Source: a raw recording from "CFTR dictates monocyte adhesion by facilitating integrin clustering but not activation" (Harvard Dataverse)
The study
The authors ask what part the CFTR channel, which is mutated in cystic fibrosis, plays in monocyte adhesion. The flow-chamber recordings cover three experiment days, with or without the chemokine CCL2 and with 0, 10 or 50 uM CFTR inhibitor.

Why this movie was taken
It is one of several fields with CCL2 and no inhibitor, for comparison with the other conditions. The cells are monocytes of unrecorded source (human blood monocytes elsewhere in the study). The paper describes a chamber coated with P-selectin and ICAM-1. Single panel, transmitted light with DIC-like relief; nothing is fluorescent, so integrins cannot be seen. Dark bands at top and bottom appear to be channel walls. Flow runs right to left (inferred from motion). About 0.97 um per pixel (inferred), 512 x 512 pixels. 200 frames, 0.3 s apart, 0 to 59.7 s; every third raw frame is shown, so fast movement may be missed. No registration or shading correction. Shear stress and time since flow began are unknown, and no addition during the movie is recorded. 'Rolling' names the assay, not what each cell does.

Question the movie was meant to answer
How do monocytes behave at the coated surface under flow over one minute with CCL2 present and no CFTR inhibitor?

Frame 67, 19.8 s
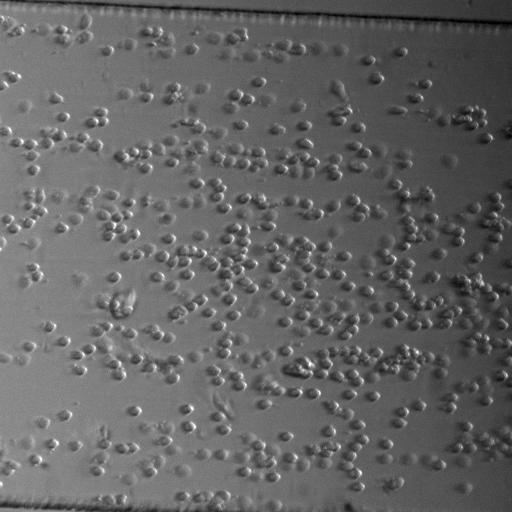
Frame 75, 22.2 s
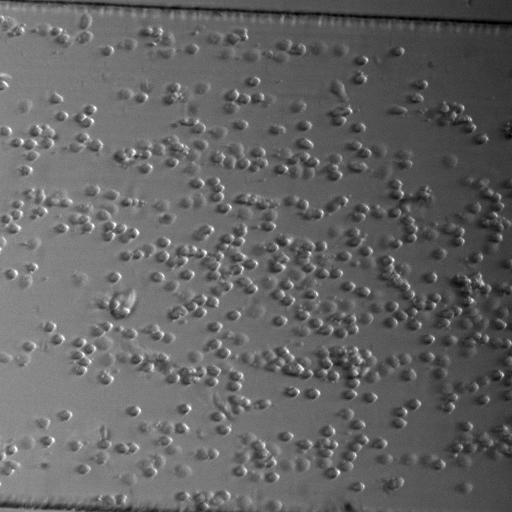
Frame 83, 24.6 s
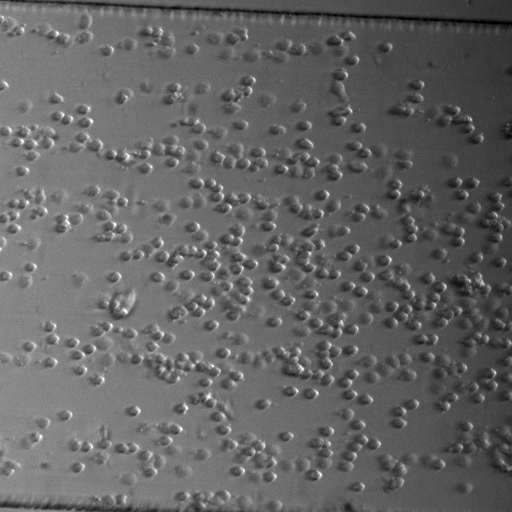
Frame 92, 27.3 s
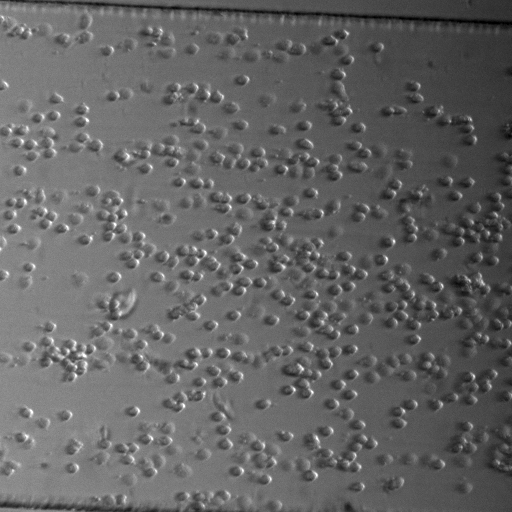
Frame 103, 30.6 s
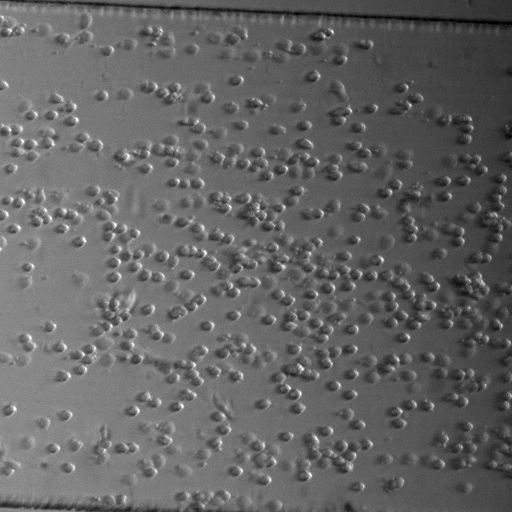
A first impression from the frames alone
Monocyte clumps repeatedly open into files lying across the flow. Seen: clumps or groups become single-file columns roughly perpendicular to flow, sometimes five or more cells long, and some later fold up or round again. Inference: a cohesive string pinned at one end should swing parallel to flow, so a transverse file needs several anchored members, draping on residents, or an unseen strand holding the cells. Flexible selectin-ligand contacts, membrane tethers, or extracellular DNA or other sticky filaments could supply the links. The notes describe individual columns but do not explain why the crosswise arrangement recurs.

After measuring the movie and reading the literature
Crosswise cell columns mostly sit on stuck cells
Short columns of monocytes lying across the flow are real, but in none of the five places checked did a large clump unfold into one: single cells or small groups joined cells or debris already stuck there.

Tests that could not be done come first: file orientation given the real resident positions, any stain for strands, selectin blocking, and the raw 10 frames/s. The cause is therefore untested.

The columns are real. In 0 of 5 named places did a large clump open into one, and in 5 of 5 resident cells or a fixed object were already there. At 56.1 s a resident doublet gains a third cell before the clump passes. At 57.9 s the main file had been in place for over five seconds. Yet small groups matter: in 4 of 5 places groups of two to four supply some members. A doublet swings onto residents in the centre, a doublet stops near the upper wall, about four cells spread on debris in the lower field, and a trio turns crosswise at 57.9 s. So the reader was partly right: small groups can drape on residents, one of the options it offered. Strands or DNA were not seen and not tested.

In 18 sampled frames, 22 of 22 sightings of four-cell crosswise chains held a stationary cell, and 81% of tracked members were stationary. These are repeated sightings, and tracking favours still cells. In other movies the count is 92 of 93, but in the no-CCL2 + inhibitor movie only 1 of 2, with 14% stationary. Crosswise chains were 1.26 (three or more) and 1.08 (four or more) times as frequent as after random shifts, without a confidence interval.

Several measurements go against pure chance. Crosswise moving pairs outlast independent pairs in 6 of 6 movies, by 3-9 points. Their speeds are matched better than distant movers' in 2 of 6, including this one. Oblique moving pairs turn crosswise above the null in 4 of 6, not in this one. In-line pairs also exceed the null in 6 of 6. Some contact or flow effect is likely, but a special crosswise link is not shown. One rank of four separate rollers travelled together for about 10 s without a clump.

The relief lighting hides neighbours in some directions by two-fold, one focal plane can make overlaps look like contacts, and every third frame was kept. These can distort counts or hide quick unfolding, but do not make columns that last seconds.

The nearest paper opened, PMC3281875, concerns a cell meeting an adherent leukocyte and notes downstream, not lateral, capture. The source paper could not be opened. The best reading, at about 70%, is crowding and draping on residents.

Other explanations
(a) Cohesive groups opening into crosswise files: about 10% as the main cause. For: 2-4-cell groups supply members in 4 of 5 named places; a doublet swings on, a group of about four spreads on debris and a trio turns crosswise. Against: 0 of 5 from a large clump; at 56.1 s the column precedes the clump.
(b) Hidden strands (DNA, tethers, slings): about 5%. For: fibre-like debris lies under or beside columns at 23.7 and 57.9 s. Against: no strand seen between members, but such strands could be below resolution. Not tested, not excluded.
(c) Cell-cell adhesion or hydrodynamic coupling favouring ranks abreast: about 15% as the main cause, and more likely as a contributor. For: the excess persistence in 6 of 6 movies, the oblique-to-crosswise excess in 4 of 6, and one 4-cell rank rolling together for about 10 s. Against: effects are small, the null is not matched for position, and the optics are biased.
(d) Optics, projection or excerpting: one focal plane projects cells at different heights, so some 'contacts' may be overlaps; relief shading hides neighbours in some directions; only every third raw frame is shown, so fast unfolding within 0.3 s could be missed. This can distort counts and hide an event, but does not create columns that stay for seconds.

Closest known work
PMC3281875 (opened at selected passages) is nearest: flow around an adherent leukocyte affects how a tumour cell meets and settles near it. Same: a stuck cell changes where a moving neighbour is held. Differs: two unlike cells; it states that capture tends to be on the downstream side, not upstream or lateral, opposite to the crosswise contacts here; no columns. Left as new: only the crosswise columns of monocytes and a possible small preference for lying abreast, cause untested.
PMC4928115 (opened at selected words): tethers and slings of rolling neutrophils; no crosswise files in the passage shown.
PMC8230032 and PMC4474963: not opened; openings only.
Selectin-based secondary capture along the flow is general knowledge, not found in the open searches.

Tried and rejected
Raw angle histograms were not used alone because of the two-fold mirror bias. The first pair-persistence run had a coding error (no 'both moving' class) and was replaced by a check. Detector check on named columns: found at frames 67-69, partly at 176-188 and in the other movie at 180-197, missed at 80 and 184. Back-tracking of chain neighbours (16% of 31 had been >16 px apart 6 s earlier, so 84% had not) does not show separate origins: it selects long-lived, stationary cells, and neutral or contrary as it is, it is reported and not used. Corrected from the first version: columns are not all built 'one cell or pair at a time', and the oblique-to-crosswise range is 0.56-0.83.

